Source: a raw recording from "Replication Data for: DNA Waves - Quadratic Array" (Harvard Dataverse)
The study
Cell-free polymer biophysics. Solutions of purified, stained DNA are driven by pressure through a square micropillar array. DNA length (1 to about 166 kbp), concentration, buffer and pressure vary between recordings. There are no cells or enzymes.

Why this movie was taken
It is one low-pressure condition of that series and was not chosen for what it shows, so it may be uneventful. Lambda DNA (48.5 kbp) is in 5x TE with beta-mercaptoethanol (inferred 3%). Widefield fluorescence, 10x; grey is DNA-bound dye (YOYO-1 per the paper), and brightness roughly follows local DNA amount and illumination. The dark lattice is fixed pillars, pitch about 18 µm; walls are also dark. The field is mid-array (inferred), about 1.60 µm/pixel (inferred). 225 frames, 42.1 ms apart, 31.97 to 41.40 s into a 120 s recording; each is an average of two raw frames, exposure 19 ms. When pressure was switched on or off and the flow direction are not recorded. Fluid can pass several pillars between frames, and single molecules are not resolved. Contrast is fixed within this movie (gamma 0.8) and not comparable with others.

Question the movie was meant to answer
At this pressure, how is DNA fluorescence distributed across the pillar array, and does that distribution change over time?

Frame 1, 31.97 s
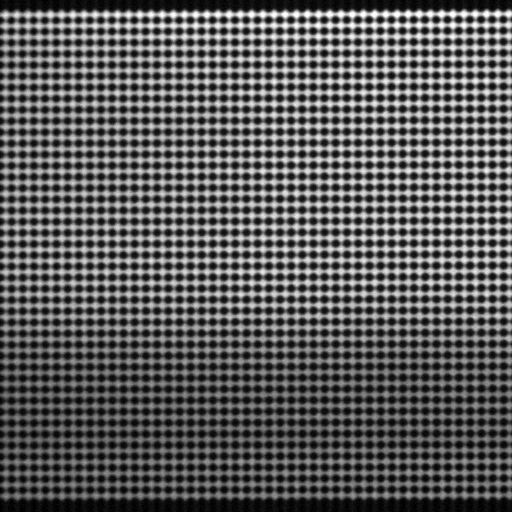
Long lambda DNA molecules fill the fluid between fixed pillars, with no cells or enzymes acting on them. At rest each molecule is a loose coil about a micrometre across, though its full length is comparable to the pillar pitch. Published overlap concentrations for lambda DNA are about 50 to 100 ng/µL [PMC6465312, PMC10893274], so at 100 ng/µL neighbouring coils probably just overlap and the solution should be weakly elastic. Pressure would push it around the pillars, where the DNA can stretch and then relax. In other work on such arrays, strong enough driving lets this elasticity organise DNA into uneven, cyclic patterns such as vortices and travelling waves. This recording asks whether 26 mbar is enough.

At present the DNA occupies the whole array without obvious bands or clumps. It is brighter in the open lanes parallel to the side walls than in the gaps between pillars along each row. Even blur from round, equally spaced pillars should dim both kinds of gap alike, so less DNA, pillar shape or directional blur may contribute. Over a larger scale, the signal is strong across about two thirds of the channel and falls to roughly half toward one side wall. In recordings of this array at higher pressures the same lanes average about 80 to 95% of the stronger side, so fixed uneven illumination is unlikely to explain most of the drop, and this side probably holds less stained DNA. One frame cannot show whether the fluid is moving.

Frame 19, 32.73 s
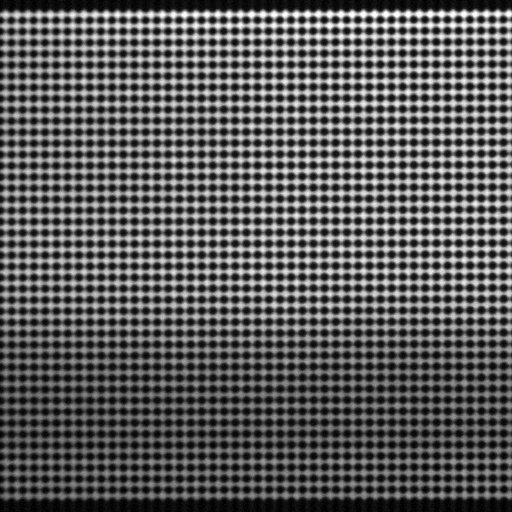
The DNA solution is flowing in an orderly stream along the channel. Faint unevenness in the DNA, only a percent or two from pore to pore, drifts one way parallel to the side walls at roughly 60 µm/s, so the fluid passes two to three pillars in this 0.76 s. Such slight, random unevenness is about what chance differences among the few thousand coils in each pore would give.

The broad distribution holds meanwhile: no large band, wave or depleted patch forms, and the fall in signal toward one side wall stays put. If the coils are being stretched around the pillars, that has not produced visible large-scale unevenness here. A real concentration difference across the channel could persist in this way, because lambda coils typically diffuse only about a micrometre in this time and orderly flow along the walls mixes neighbouring lanes little.

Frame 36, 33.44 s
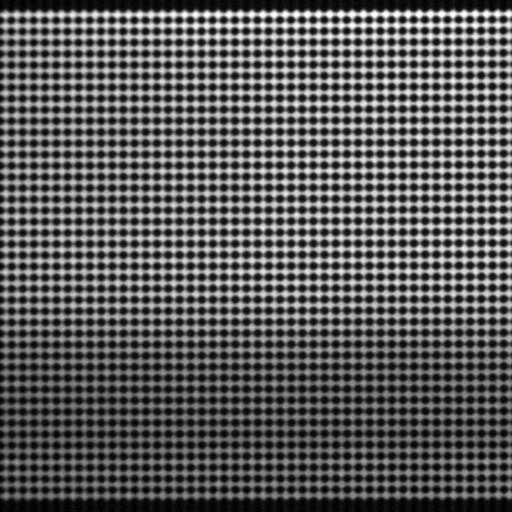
The DNA solution keeps flowing along the channel at about the same speed, carrying its faint unevenness with it, but shows no large-scale reorganisation. Over this further 0.71 s no broad band, depleted patch or front appears between the pillars, and the dimmer side of the channel keeps its position and extent.

The steadiness now covers about 1.5 s. In other work, an isolated lambda coil in a water-like buffer relaxes from stretching in roughly a tenth of a second, and overlapping coils take longer. At this speed the fluid meets a new pillar about every 0.3 s, so the molecules have probably had time to deform and recoil several times. Any such cycles are too weak to redistribute DNA on a large scale, or are averaging out within each pore below what this imaging resolves. A slower pattern, with a period of many seconds, is not yet excluded.

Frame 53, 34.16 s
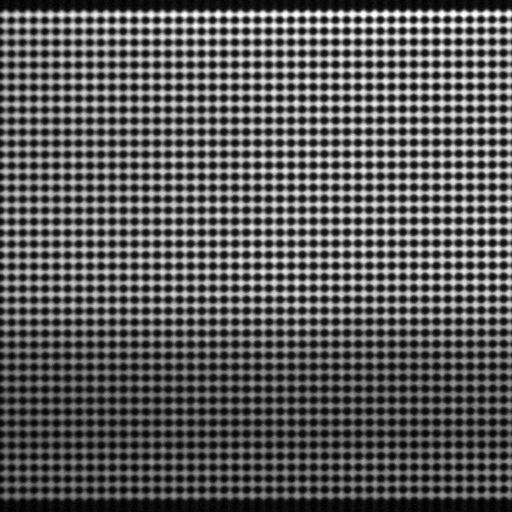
The DNA solution flows on without large-scale reorganisation. Over this 0.72 s the pores stay evenly filled apart from slight mottling, no broad band or depleted patch forms, and the weaker signal toward one side wall keeps its position. The mottling moves coherently down the lanes at roughly 60 µm/s. It is random and faint, so it marks DNA carried by the stream and gives no evidence of an elastic wave.

The steady state now spans about 2.2 s. Overall DNA fluorescence shows no obvious decline in that time. Fresh stained DNA is continually replacing what is in view, so slow bleaching could be hidden. The simplest reading is that any elastic stress in the coils at 26 mbar is too weak to gather DNA into large-scale patterns, though slow cycles remain possible.

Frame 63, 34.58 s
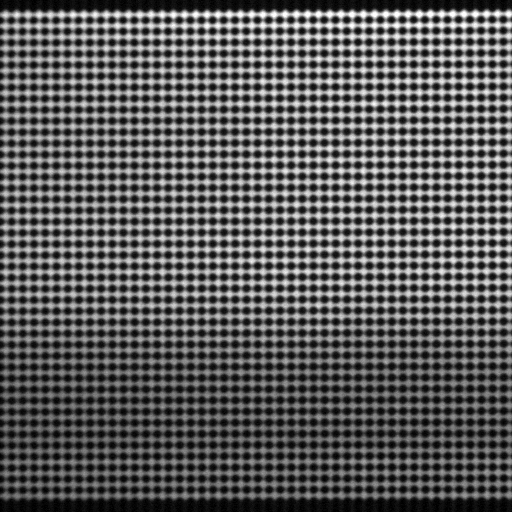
The DNA solution keeps its steady flow and did not visibly reorganise over this 0.42 s. The pores stay evenly filled, no broad band, depleted patch or front forms, and the weaker signal toward one side wall holds its place.

The flow runs parallel to the side walls, so the dimmer gaps lie between successive pillars along the stream, where fluid is sheltered and nearly stagnant. The open lanes keep the same brightness relative to these gaps, so coils are not visibly building up beside pillars or being drawn out of the gaps. In other pillar arrays, slow flow of DNA leaves stable dead zones poor in DNA around the pillars [PMC10603618], which may contribute to the dim gaps here. Coils probably deform the same way at each pillar, with DNA entering and leaving every pore at equal rates.

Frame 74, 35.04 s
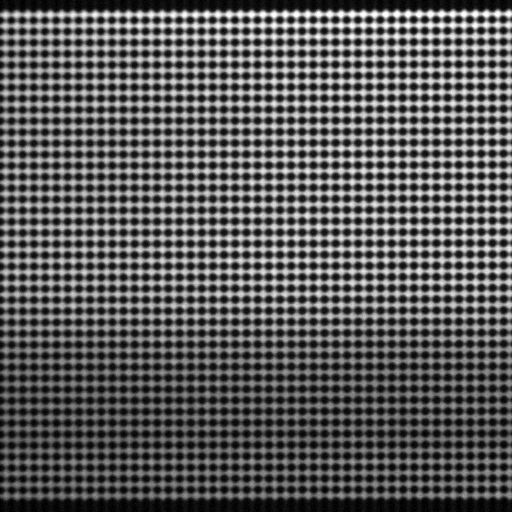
The flowing DNA solution again did not visibly reorganise. Over this 0.46 s no broad band, depleted patch or front forms between the pillars, while the faint random unevenness keeps drifting along the lanes. The uniform pore filling now spans about 3.1 s, so large-scale elastic waves with periods of a second or less look unlikely here, while slower ones remain possible.

Most of the drop in DNA signal across the channel occurs over about eight pillar rows, then the signal roughly levels off, and this border runs along the whole visible channel. A difference in concentration between neighbouring streams, carried along by orderly flow, would look like this, because lambda coils diffuse too slowly to erase it in seconds. The weaker stream also moves slightly faster, as a less viscous, DNA-poorer solution would under the same pressure. Fixed uneven illumination could not produce that speed difference.

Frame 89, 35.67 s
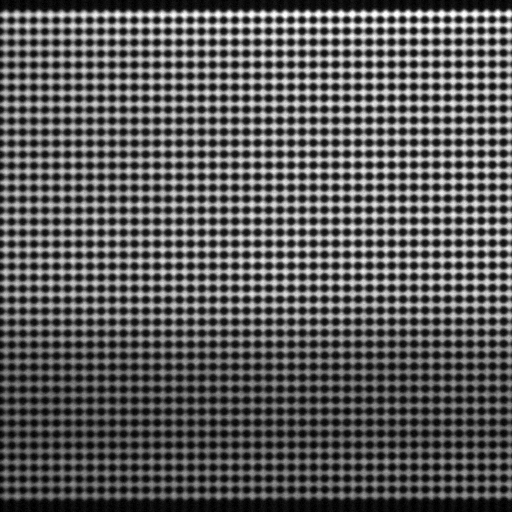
The DNA solution flows on and did not visibly reorganise over this 0.63 s. The pores stay evenly filled, and no broad band, depleted patch or front forms between the pillars. The uniform state now spans about 3.7 s, so patterns cycling within a second or two look increasingly unlikely at 26 mbar, while slower ones remain possible.

The border between the stronger and weaker DNA signal offers a test of sideways transport. It crosses the area that varied most here, yet it neither bends, ripples nor visibly broadens. The border probably marks a real difference in DNA concentration, so elastic vortices or waves carrying coils across lanes should distort it. Its steadiness while fluid streams past at roughly 60 µm/s therefore implies that the DNA keeps to its lanes, with little exchange beyond slow diffusion.

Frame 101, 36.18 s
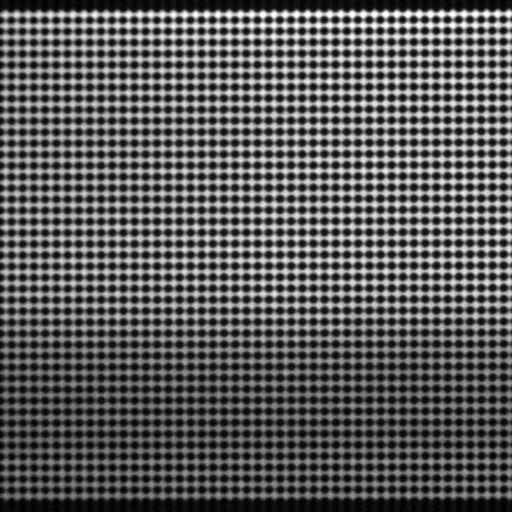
The flowing DNA solution did not visibly reorganise over this 0.51 s. The pores stay evenly filled, and only the faint random unevenness drifts along the lanes, even in the strongly fluorescent region that varied most. The uniform state now spans about 4.2 s, which extends the case against large-scale elastic patterns cycling within a couple of seconds at 26 mbar.

The fluid beside the side walls adds one detail. In other work, flowing DNA can drift away from a wall and leave a coil-poor layer there, typically only micrometres thick. Here the lane along the wall on the stronger side is brighter than those farther in, by roughly a quarter, and it stays so, so no broad depleted layer is visible. The wider opening beside the wall may account for the extra brightness. A thin layer could still be hidden by blur, and this slow flow may be too weak to drive much migration.

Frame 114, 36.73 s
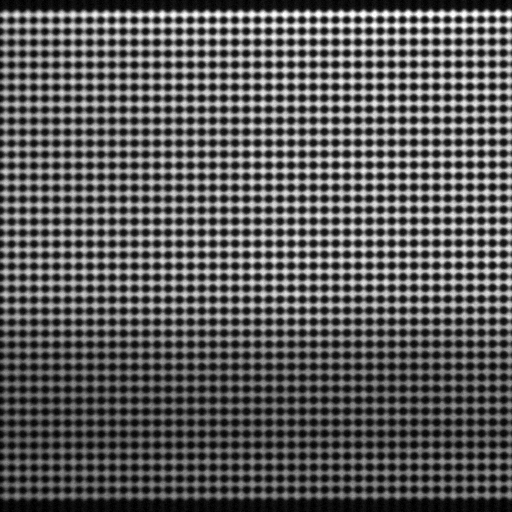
The flowing DNA solution did not visibly reorganise over this 0.55 s. The pores stay evenly filled, the border between stronger and weaker signal keeps its place, and no broad band or depleted patch forms. The uniform state now spans about 4.8 s.

The spatial evenness also narrows the earlier allowance for slow patterns. A slowly travelling elastic wave would still leave DNA-rich and DNA-poor stretches along the channel at any instant, even if they barely moved. Across the roughly 45 pillar spacings in view, about 0.8 mm, each lane varies only gently and steadily along its length, with no repeating bands. Recordings at other pressures share that gentle variation, so it is probably illumination. What travels with the stream is fine and random, only a percent or two from pore to pore. A slow pattern would therefore have to be longer than this view, too faint to see, or absent during these seconds. The coils are probably too weakly stretched to gather collectively at 26 mbar.

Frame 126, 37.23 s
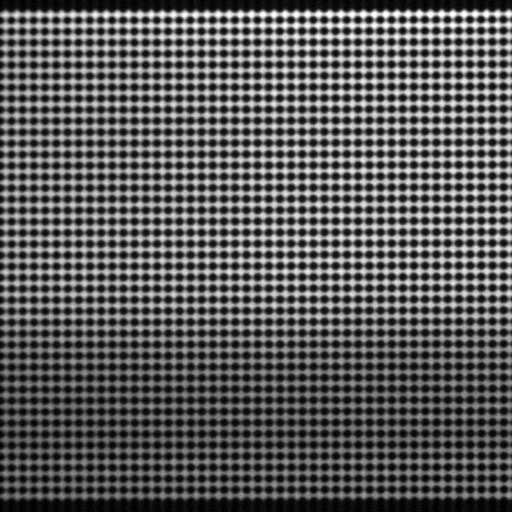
The flowing DNA solution did not visibly reorganise over this 0.50 s. The pores stay evenly filled, the border between stronger and weaker signal neither bends nor shifts, and no broad band or depleted patch forms. The uniform state now spans about 5.3 s, many times the expected relaxation time of a lambda coil, so repeated stretching and recoil, if it occurs, is not building into a visible collective pattern at 26 mbar.

The weaker side adds one small point. The DNA signal there is no lower in the lanes next to the wall than several rows farther in, and recovers slightly. Coils migrating away from that wall would leave the wall lanes dimmest, so such migration is probably not what makes this side dim. A DNA-poorer stream carried in from upstream fits better, although its origin is outside the view.

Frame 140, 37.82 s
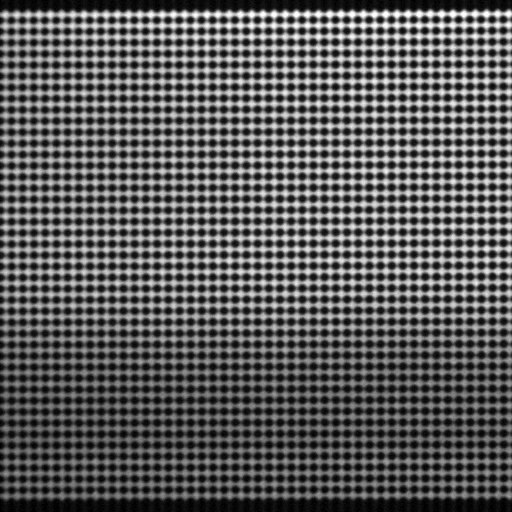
The flowing DNA solution did not visibly reorganise over this 0.59 s. The pores stay evenly filled, and no broad band, depleted patch or front forms. The area that varied most includes the border between stronger and weaker signal, yet the border neither moves nor bends there. The uniform state now spans about 5.9 s.

That persistence is expected of side-by-side streams. With a typical lambda diffusion coefficient of about half a square micrometre per second, a coil would wander only 2 to 3 µm sideways in this time, well under one pillar pitch, while the flow carries it some 20 pillars downstream. Smoothing a concentration step several rows wide by diffusion alone would probably take hours. Only sideways stirring could distort such a step within seconds, and none is visible, so the DNA is probably moving in orderly, nearly parallel streams at 26 mbar.

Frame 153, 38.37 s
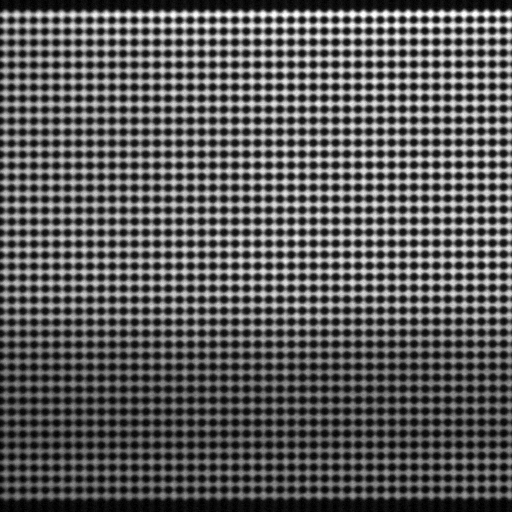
The flowing DNA solution did not visibly reorganise over this 0.55 s. The pores stay evenly filled, the border between stronger and weaker signal neither moves nor bends, and no broad band, depleted patch or front forms. The uniform state now spans about 6.4 s.

A wave passing too quickly to follow is also unlikely to be hiding here. The DNA in the lanes moves at roughly 60 µm/s, only about a seventh of a pillar spacing per frame, so bands carried with the stream would stay sharp even if they were just a few pillars long. None appears beyond the faint random unevenness. The coils are therefore probably not gathering collectively on any scale from a few pillars up to this view at 26 mbar.

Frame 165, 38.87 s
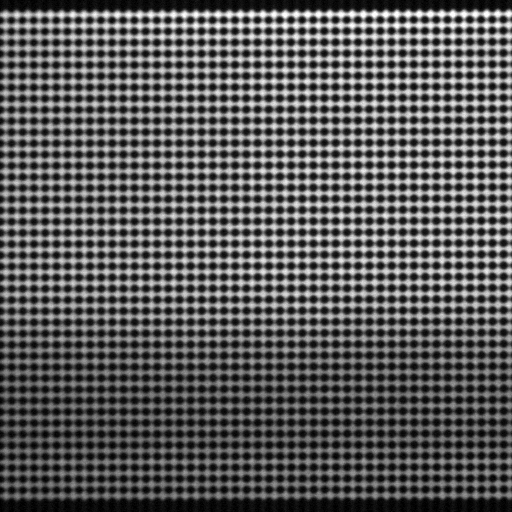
The flowing DNA solution did not visibly reorganise over this 0.50 s. The pores stay evenly filled, the border between stronger and weaker signal holds its place, and no broad band, depleted patch or front forms. The uniform state now spans about 6.9 s.

The DNA is also not visibly collecting on the pillars. Long DNA can hook around posts or stick to their surfaces, and a growing deposit should appear as a persistent bright rim or clogged gap, but none develops here although fresh DNA streams past each pillar the whole time. Brief hooking of single molecules would go unseen, but little DNA can be sticking for good.

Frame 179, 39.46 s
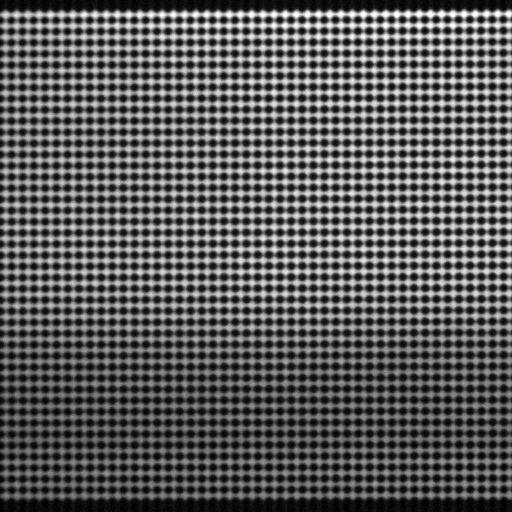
The flowing DNA solution did not visibly reorganise over this 0.59 s. The pores stay evenly filled, the border between stronger and weaker signal neither moves nor bends where it crosses the area that varied most, and no broad band, depleted patch or front forms. The uniform state now spans about 7.5 s.

The flow speed gives that span a meaning. At 60 to 70 µm/s, about 0.5 mm of solution has entered this stretch of channel since the start, replacing more than half the DNA in view with molecules from upstream. The incoming DNA looks the same as what it replaced, so the supply from upstream is steady, and the difference between the two sides of the channel must be continually renewed by the streams feeding it.

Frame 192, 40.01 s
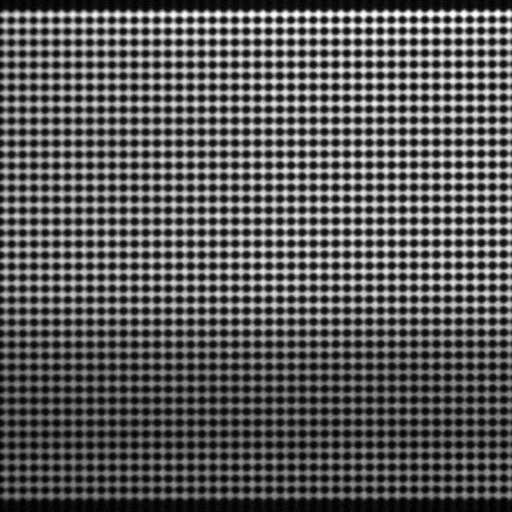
The flowing DNA solution did not visibly reorganise over this 0.55 s. The pores stay evenly filled, the border between stronger and weaker signal holds its place, and no broad band, depleted patch or front forms. The uniform state now spans about 8.0 s.

The flow speed also suggests what the coils are doing. At roughly 60 µm/s along the lanes, a coil meets a new pillar about every 0.3 s, longer than the tenth of a second or so that an isolated coil needs to relax. Most coils could therefore recoil between pillars, unless overlap with their neighbours slows them markedly. Shear in the narrow gaps may still stretch some of them. In related arrays, slowly flowing DNA showed little preferred orientation [PMC10893274]. Any stretching here does not visibly gather DNA, though this imaging does not report the shape of individual molecules.

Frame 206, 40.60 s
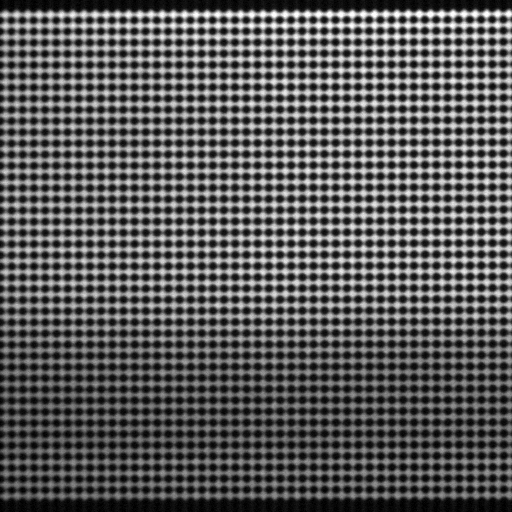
The flowing DNA solution did not visibly reorganise over this 0.59 s. The pores stay evenly filled, the border between stronger and weaker signal neither moves nor bends where it crosses the area that varied most, and no broad band, depleted patch or front forms. The uniform state now spans about 8.6 s.

The DNA signal also stays nearly constant overall. The stronger side has dimmed by less than 1% since the start and the weaker side hardly at all. Because the solution is flowing, DNA is entering and leaving this stretch at closely matched rates, and the speed itself shows no trend, as expected of a flow that has settled rather than one still responding to a pressure change. The slight loss could be a little bleaching or a slow change in what arrives from upstream. Either way, coils are not visibly gathering at 26 mbar during these seconds.

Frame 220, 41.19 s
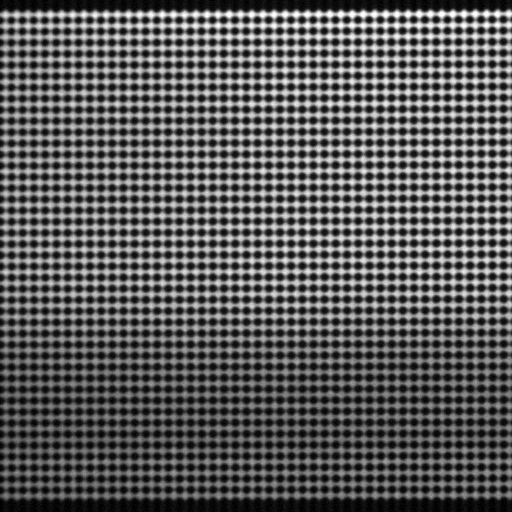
The flowing DNA solution did not visibly reorganise over this 0.59 s. The pores stay evenly filled, the border between stronger and weaker signal holds its place through the area that varied most, and no broad band, depleted patch or front forms.

The uniform state now spans about 9.2 s, nearly the whole recorded window, so the movie's question has a plain answer for these seconds: the DNA signal is even from pore to pore to within a few percent, uneven across the channel, and steady in time while the solution streams past at roughly 60 µm/s. At 26 mbar the coils probably do not interact strongly enough through elastic stress to gather into large patterns, although cycles slower than this window could escape notice. Imaging a uniform dye solution in the same field would show how much illumination adds to the dim side, and tracer particles would map the flow inside each pore.

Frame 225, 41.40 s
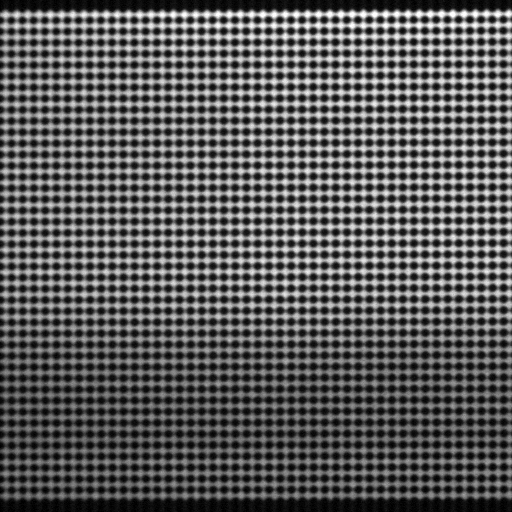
The flowing DNA solution did not visibly reorganise over this last 0.21 s. The pores stay evenly filled, the weaker signal toward one side wall keeps its place, and no broad band, depleted patch or front forms. The steady state therefore spans the whole 9.4 s window, during which roughly 0.6 mm of DNA solution has passed through the view.

The elasticity of the solution was thus tested, but gently. With one to two times as much DNA as lambda coils need to begin overlapping [PMC6465312, PMC10893274], it can store some elastic stress. The flow passes the pillars only several times faster than an isolated coil would diffuse flat, or at most about ten times faster than even crowded coils relax. In arrays of triangular pillars, waves appeared only when that ratio, the Deborah number, reached roughly 100 or more [PMC10603618]. The absence of a pattern at 26 mbar is therefore what such weak driving should give.

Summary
Purified lambda DNA coils fill the fluid between fixed pillars, with no cells or enzymes acting on them. At 100 ng/µL the coils probably just overlap, so flow around pillars could stretch them and store some elastic stress. In other work on such arrays, strong driving turns this stress into vortices and travelling waves that redistribute DNA.

None of that appeared here, although the solution was flowing. Faint, random unevenness in the DNA, a percent or two from pore to pore, drifts one way along the lanes at roughly 60 to 70 µm/s, at a steady speed, up to about a fifth faster where the DNA signal is weaker. At 31.97 s the DNA filled the pores evenly, with a stronger signal across about two thirds of the channel and roughly half as much toward one side wall. The same distribution persists at 34.58, 37.23, 39.46 and 41.40 s. No broad band, depleted patch or front formed, the border between stronger and weaker signal stayed within about 2 µm, and no deposit grew on the pillars.

Coils were therefore carried past some 30 pillars in orderly streams without gathering collectively. Individual molecules could still have been stretched. The driving was weak: a rough Deborah number of about 1 to 10, against roughly 100 or more for waves in related arrays of triangular pillars [PMC10603618].

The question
Fluorescence repeats regularly from pore to pore, is brighter in the open lanes than in the gaps between successive pillars along the flow, and drops across about eight rows toward one side wall. It shows no lasting change over 9.4 s beyond a dimming of less than 1% on the stronger side.

The dimmer side probably holds less DNA. In recordings of this array at higher pressures the same lanes average about 80 to 95% of the stronger side, against just over half here, and the dim stream flows faster, as a less viscous solution should. Bound dye per DNA could also differ. The steadiness belongs to a flowing solution at nominally 26 mbar. Slower cycles and the other 110 s of the recording remain untested.

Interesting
1. The DNA signal drops across several pillar rows, then levels off or slightly recovers toward the dim-side wall, and the flow is faster on that side. Side-by-side streams of different DNA concentration are the likeliest cause, and I am fairly confident of that but not of where they arise. Imaging uniform dye would remove the remaining illumination doubt, and following the border upstream would find its origin.

2. The DNA signal is weaker in the gaps between successive pillars along the flow than in the open lanes. Even blur in a square array of round pillars should dim both alike, and at 66 mbar the two are closer, so DNA-poor dead zones in the sheltered gaps are plausible; directional blur or pillar shape could contribute. Confocal imaging of lambda DNA, 1 kbp DNA and free dye, with pressure on and off, would test this.

3. The DNA signal shows little bleaching and no growing pillar deposits. Resupply by the measured flow could hide bleaching, while the steady passage of fresh DNA makes the lack of sticking more telling. Stopping the flow would expose bleaching, and rinsing with DNA-free buffer would expose stuck molecules.

